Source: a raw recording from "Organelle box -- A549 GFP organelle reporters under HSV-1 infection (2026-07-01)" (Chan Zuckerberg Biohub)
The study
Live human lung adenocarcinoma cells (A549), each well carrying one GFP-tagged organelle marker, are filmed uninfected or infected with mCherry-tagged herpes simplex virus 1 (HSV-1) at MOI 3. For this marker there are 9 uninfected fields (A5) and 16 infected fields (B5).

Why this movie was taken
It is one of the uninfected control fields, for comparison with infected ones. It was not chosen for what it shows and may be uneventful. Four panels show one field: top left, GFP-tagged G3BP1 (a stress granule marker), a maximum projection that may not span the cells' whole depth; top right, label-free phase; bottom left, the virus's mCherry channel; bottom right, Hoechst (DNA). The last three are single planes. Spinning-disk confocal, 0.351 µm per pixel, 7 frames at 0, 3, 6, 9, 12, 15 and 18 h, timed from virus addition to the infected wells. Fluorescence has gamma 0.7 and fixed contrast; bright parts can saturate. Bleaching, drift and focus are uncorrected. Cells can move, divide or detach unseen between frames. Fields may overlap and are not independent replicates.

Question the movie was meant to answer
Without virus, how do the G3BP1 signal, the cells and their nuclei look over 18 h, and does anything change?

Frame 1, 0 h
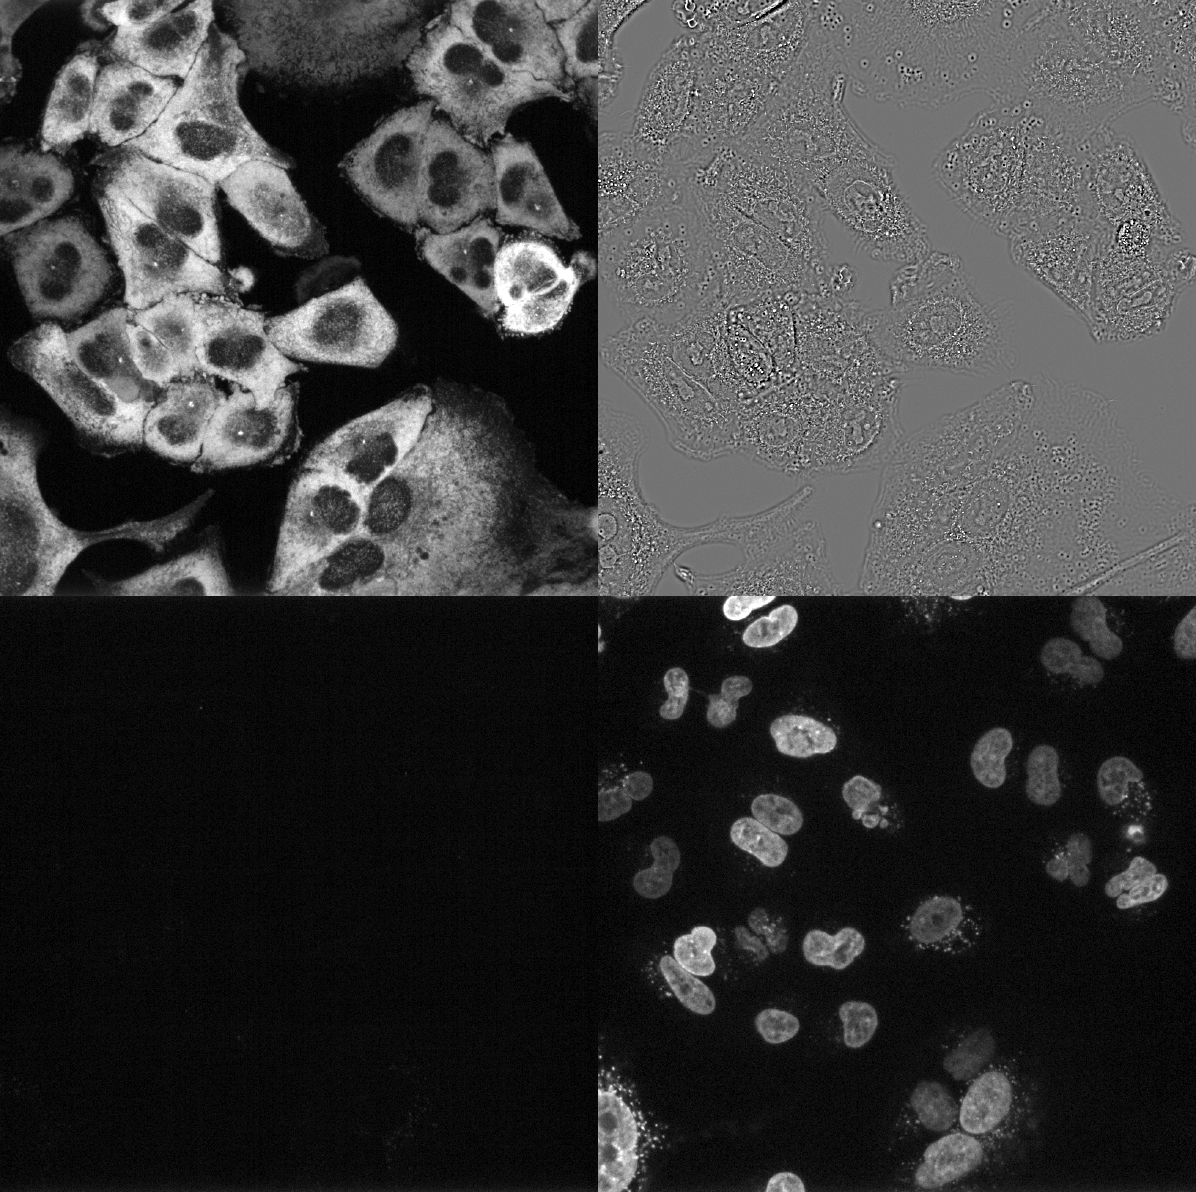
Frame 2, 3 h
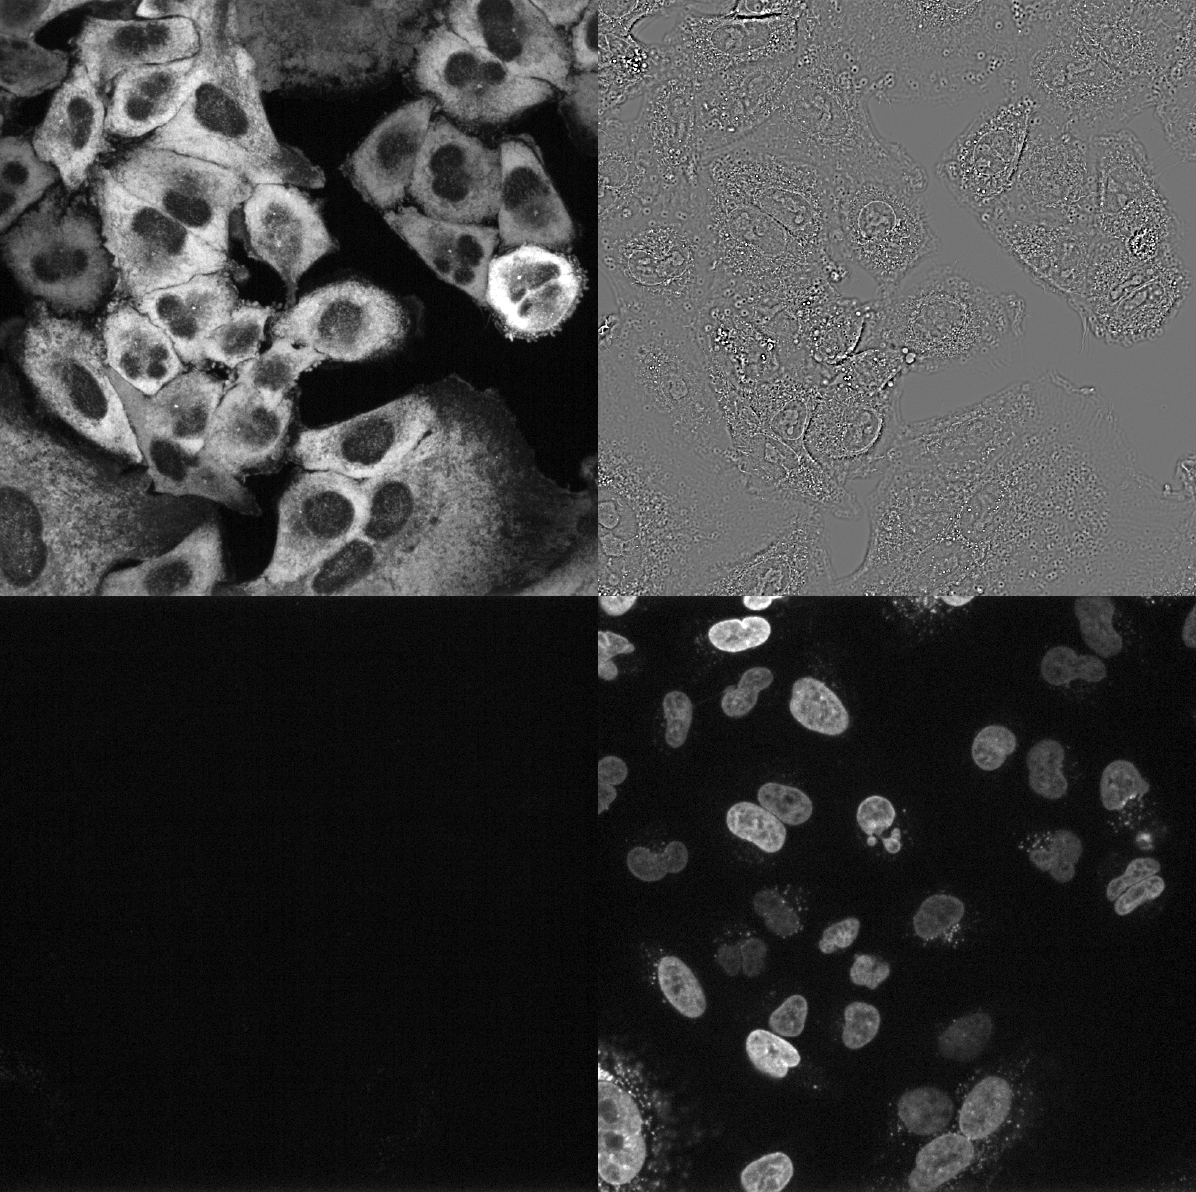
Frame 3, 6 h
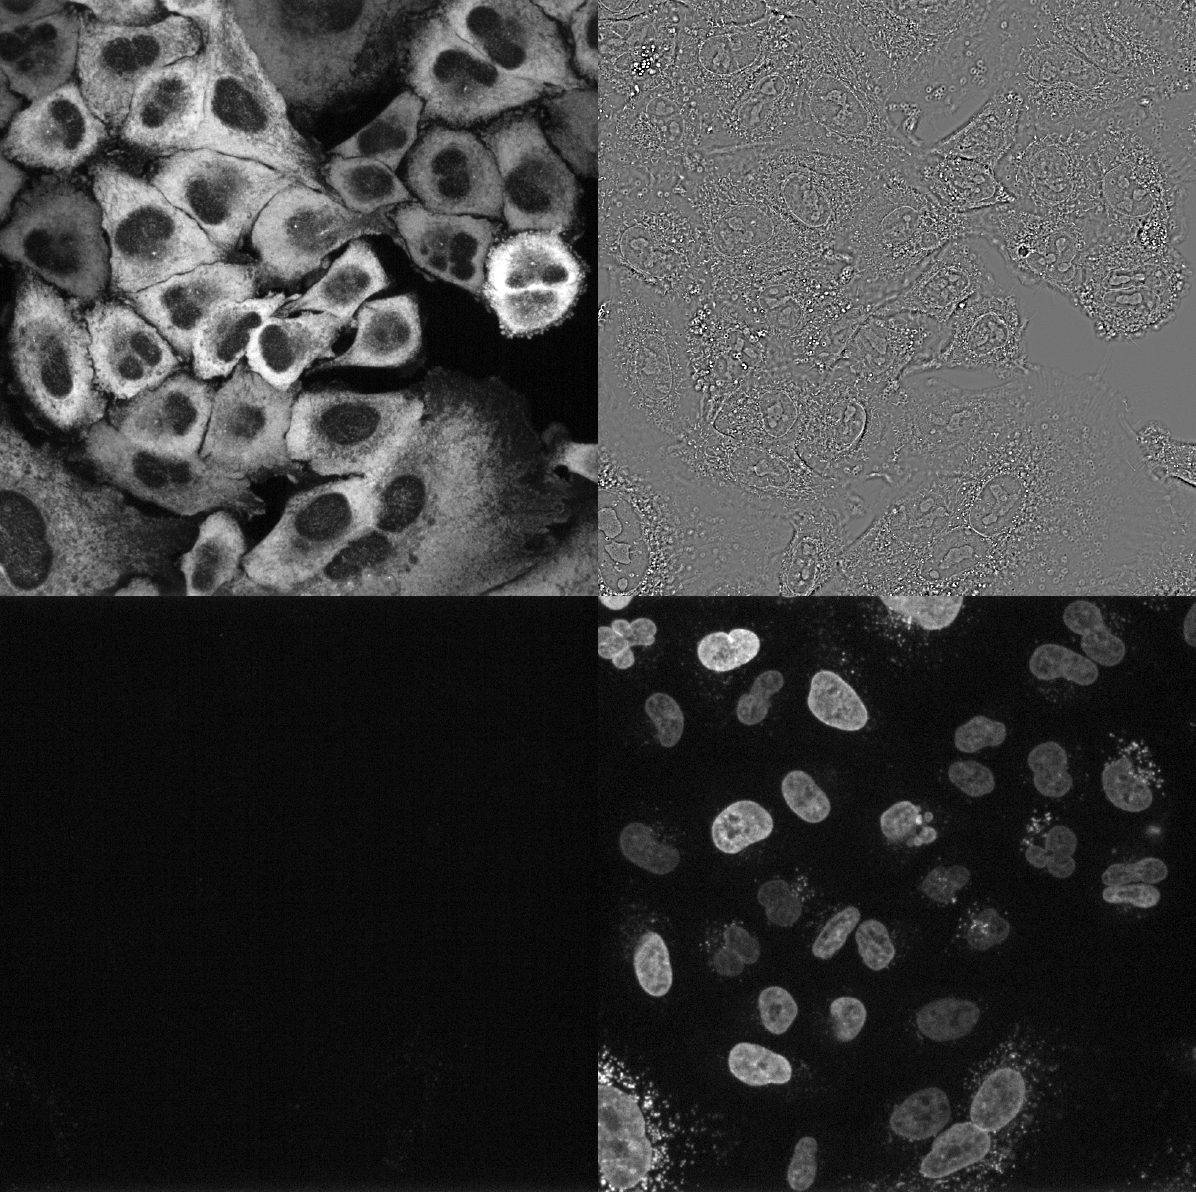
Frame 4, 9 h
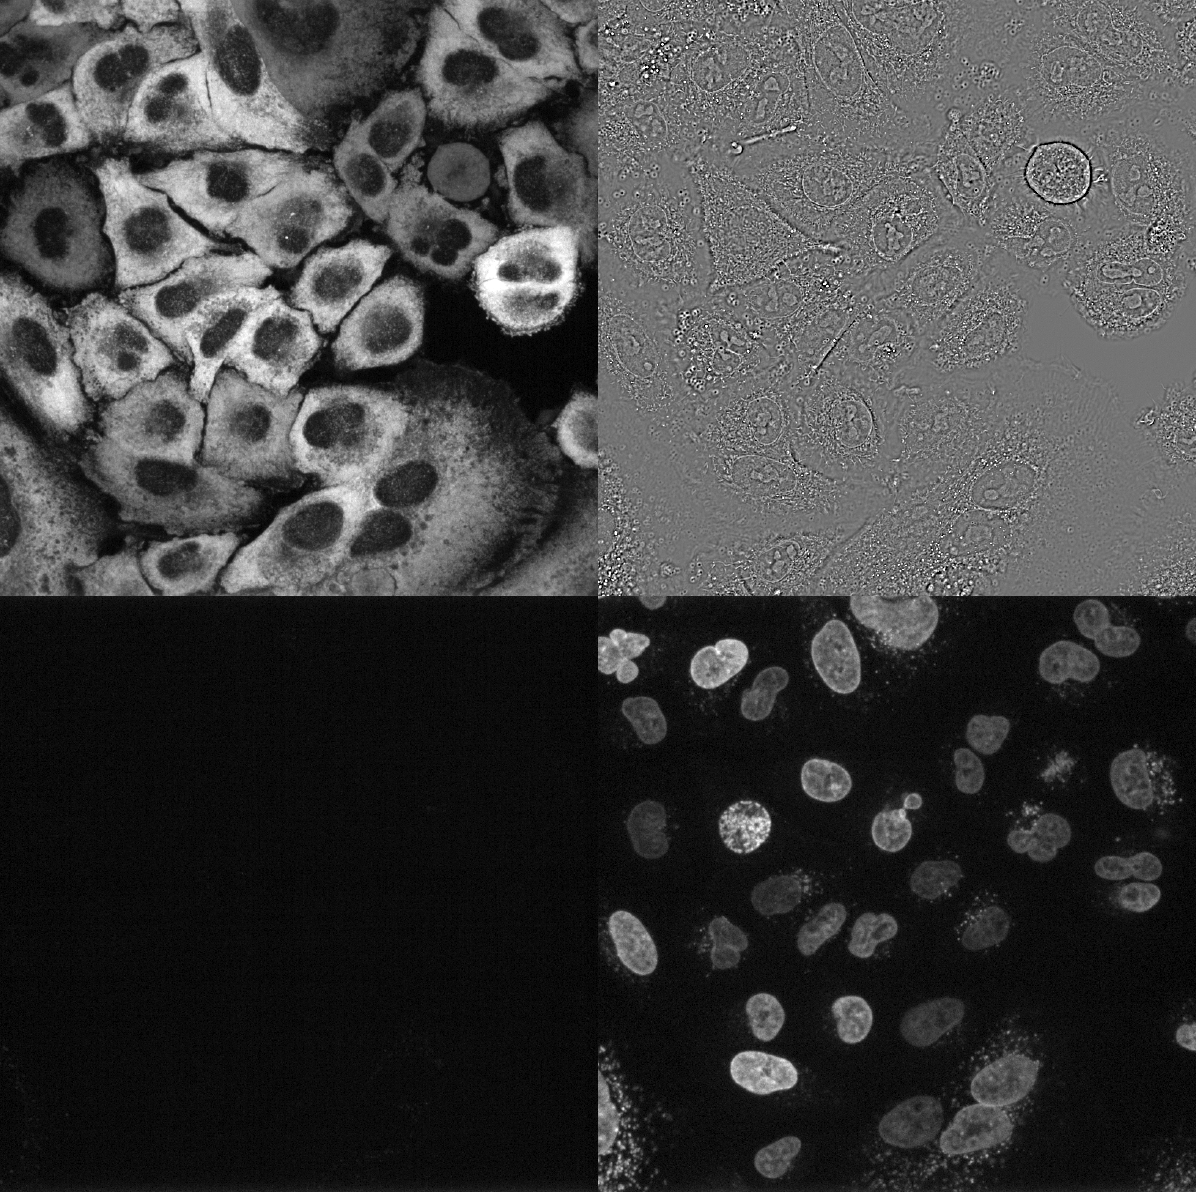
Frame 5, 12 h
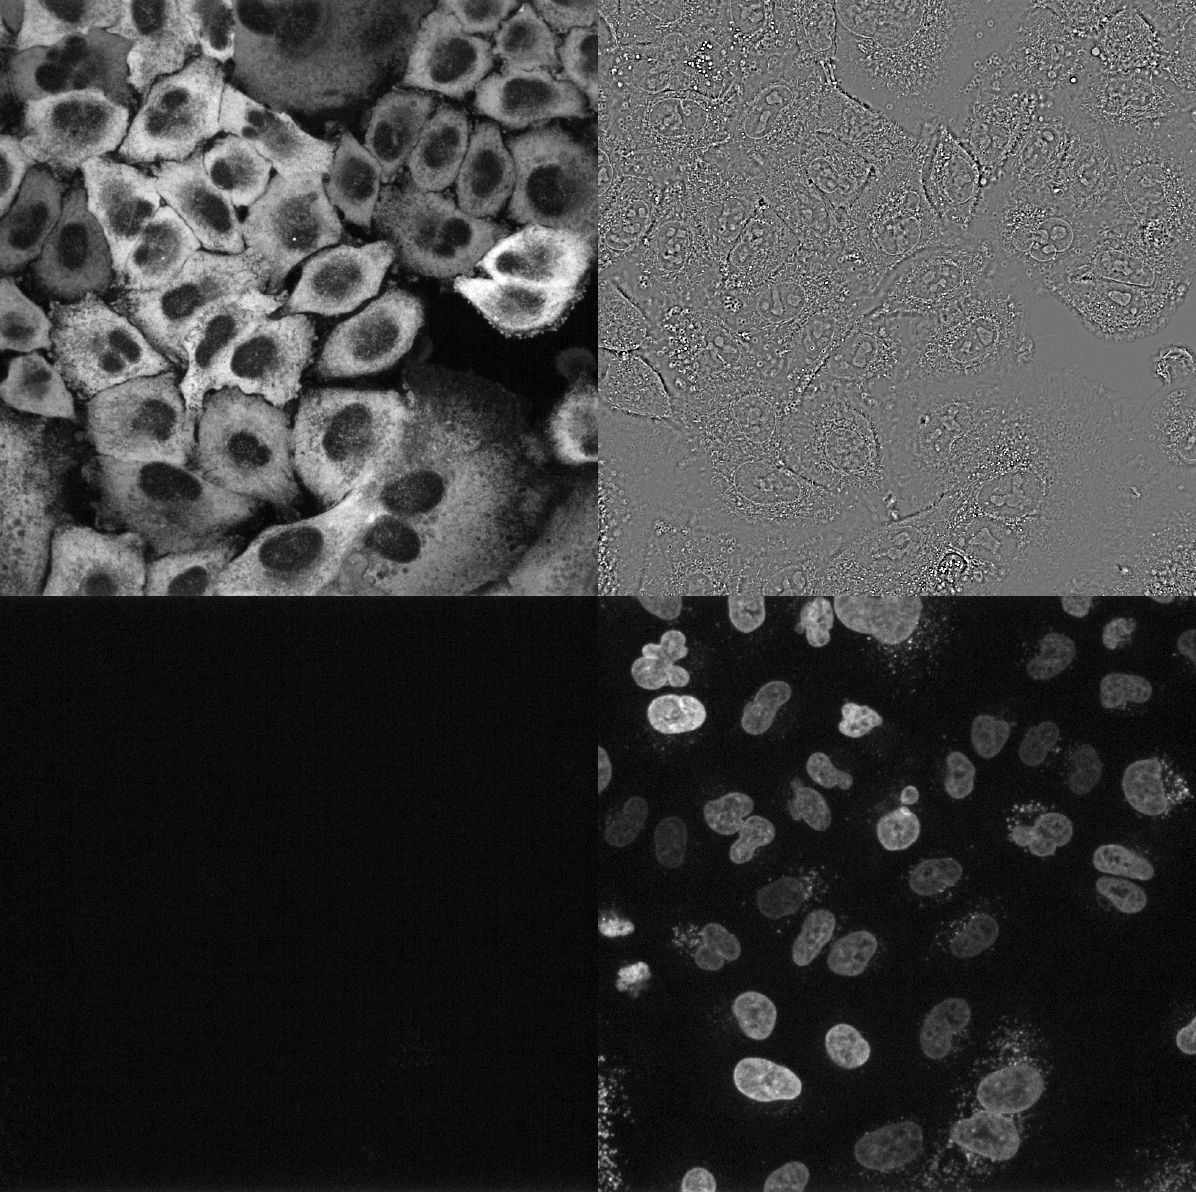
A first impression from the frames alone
One cell combines micronuclei, a long-lived G3BP1 dot and weak apparent exclusion of G3BP1 from its nucleus. Seen: this cell has extra DNA bodies and one bright G3BP1 dot in most frames, two at 9 h. In the G3BP1 projection its nuclear void is fainter than in most neighbours through about 12 h. Known: G3BP1 has been reported to help cGAS engage DNA, and micronuclear envelopes can rupture. Inference: the dot could be G3BP1 gathered at exposed DNA, a centrosome-associated pool or a tag aggregate, and the weak void could mean a leaky nucleus. Cytoplasm above or below the nucleus in a thick cell is the simpler explanation for the weak void. The notes treat the dot and micronuclei separately.

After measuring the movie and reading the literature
A lasting stress-granule-protein dot over one nucleus
One uninfected lung cancer cell with small extra nuclei keeps a pinpoint of the stress-granule protein G3BP1 over its main nucleus for 18 hours, on the side away from the extra nuclei, and its nucleus looks poorly cleared of the protein mainly in the first 6 hours, probably because the cell was thick.

The decisive tests, the z position of the dot, a mid-plane nuclear ratio and centrosome, lamin and NLS markers, could not be run. What follows is one cell seen in a maximum projection, with DNA in a single plane.

In this uninfected A549 cell the main nucleus is accompanied by several small DNA bodies, reduced to one or two larger ones by 9 h. The first reader linked them to a G3BP1 dot and to weak nuclear exclusion of G3BP1. All three exist, but measurements pull them apart.

The lasting dot is not at the DNA bodies. In 7 of 7 frames it falls within the main nucleus's outline, on roughly the opposite side from the bodies and 11.5-15.5 um from their centroid. It is near noise at 0 h, then brightens to saturation. A second focus or streak lies beside the nucleus at 0, 3, 6 and 9 h. It may be the ordinary juxtanuclear dot: at 0 h, 28 of 97 uninfected nuclei without detected small bodies have one.

The weak void is chiefly early. With one mask for all nuclei, the cell's nuclear-to-cytoplasmic G3BP1 is 0.60, 0.41 and 0.30 at 0-6 h, the highest in its field, then 0.22-0.23 at 9-15 h, within the field's range. Spreading of a thick cell explains the fall, and smaller nuclei tend to have higher ratios. Against this, the ratio returns to 0.31 at 18 h, again the highest, perhaps from an overlapping neighbour. Projection could produce the whole effect; a leak that reseals is not excluded.

The persistent dot is unusual: 1 of 56 over-nucleus tracks in four uninfected fields lasts five frames. Whether it is attached to the nucleus is unsettled. It holds its place better in a frame turning with the nucleus-micronucleus axis (3.7 against 6.6 px), but chromatin texture did not clearly follow that turn, and it lies beside the brightest chromatin spot in only 3 of 7 frames. Projection could also place a centrosome or surface debris over the nucleus. An aggregate or concentrated pool in a nuclear-envelope pocket remains my preferred, inferred reading; pockets with a cytoplasmic core are known.

Published work links G3BP1 to cGAS on cytosolic chromatin and shows nuclear G3BP1 in herpesvirus-infected but not mock-infected cells. In the passages read, neither describes this dot. The record has no paper.

Verdict: the parts are real with corrections to dot count, place and timing; the micronuclear-DNA and leaky-nucleus readings are not supported. What is left as new is a single long-lived dot in one cell.

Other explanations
G3BP1 gathered on micronuclear DNA (persistent dot <0.05; second focus about 0.1). For: the 6 h streak is 3 um from a body. Against: the lasting dot is opposite the bodies in 7 of 7 frames; no G3BP1 coat is seen on the bodies; juxtanuclear dots occur without detected bodies.

Leaky main nucleus (about 0.15). For: weakest exclusion in the field at 0, 3, 6 and 18 h. Against: the void lies within the field range at 9-15 h while bodies persist. An NLS reporter is needed.

Persistent dot is a centrosome above or below the nucleus (about 0.3). For: similar small size to neighbours' foci; rotation test inconclusive. Against: it coexists with a second focus at 0-9 h (although centrosomes can separate) and lasts in projection over the nucleus, unlike the other 55 uninfected tracks.

Plain cytoplasm filling a pocket (about 0.1). Against: from 3 h the peak exceeds nearby cytoplasm, about twofold at 12 h, though single-pixel maxima exaggerate this.

Hot pixel or debris bright in all channels (<0.03): it moves with the cell and lacks mCherry. GFP-only debris on the surface is not fully excluded.

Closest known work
Nearest opened: PMC7536198 (by keyword): G3BP1 promotes association of cGAS with cytosolic chromatin fragments in senescent WI-38 cells. Same: G3BP1 and extranuclear DNA. Differs: fixed senescent cells, cGAS scored; here the lasting dot is not at the extra DNA.

PMC11998503 (by keyword): G3BP1 enters the nucleus in pseudorabies- and HSV-1-infected cells, and is seen only in the cytoplasm in mock-infected cells. Same: G3BP1 at the nucleus. Differs: virus-driven; here one uninfected cell.

PMC9243388 (by keyword): review of nuclear-envelope invaginations with a cytoplasmic core, associated with heterochromatin and found in many tumour lines. Same: would place cytoplasmic protein beside chromatin within the nuclear outline. Differs: the passages seen do not concern G3BP1.

PMC13431489 (by keyword): GFP-G3BP1 granules and STING signalling in HSV-1 infection. Differs: no micronuclei or lasting nuclear dot in passages seen.

PMC9894866, PMC10837050 (abstract openings only): micronuclear rupture and cGAS. Same: micronuclei. Differs: no G3BP1 in the text seen.

PMC11635782 (by keyword): intranuclear G3BP1 mRNA, not protein foci.

Left as new: one long-lived G3BP1 dot over the nucleus of one uninfected cell, location in depth unknown. Ten searches do not establish that it is unreported.

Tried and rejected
A first dot detector was too permissive (986 hits in one frame) and was discarded. Automatic nuclear matching lost this cell in five of seven frames; it was re-masked and all main-field nuclei re-measured with that mask. Dots by presence of small DNA bodies: 4 of 43 nucleus-frames with bodies, 108 of 848 without: no enrichment, but few cases, repeated nuclei, and the classifier misses bodies and dots visible here, so not evidence of absence. The strongest other 'in-nucleus' hits were mostly at clefts or edges, or between nuclei, when viewed. Texture registration gave weak rotation estimates that do not clearly support the turning. Distance to the brightest chromatin spot was short in 3 of 7 frames only. The detector found the persistent dot in 5 of 7 frames, missing 0 and 3 h. One search was refused after the limit.

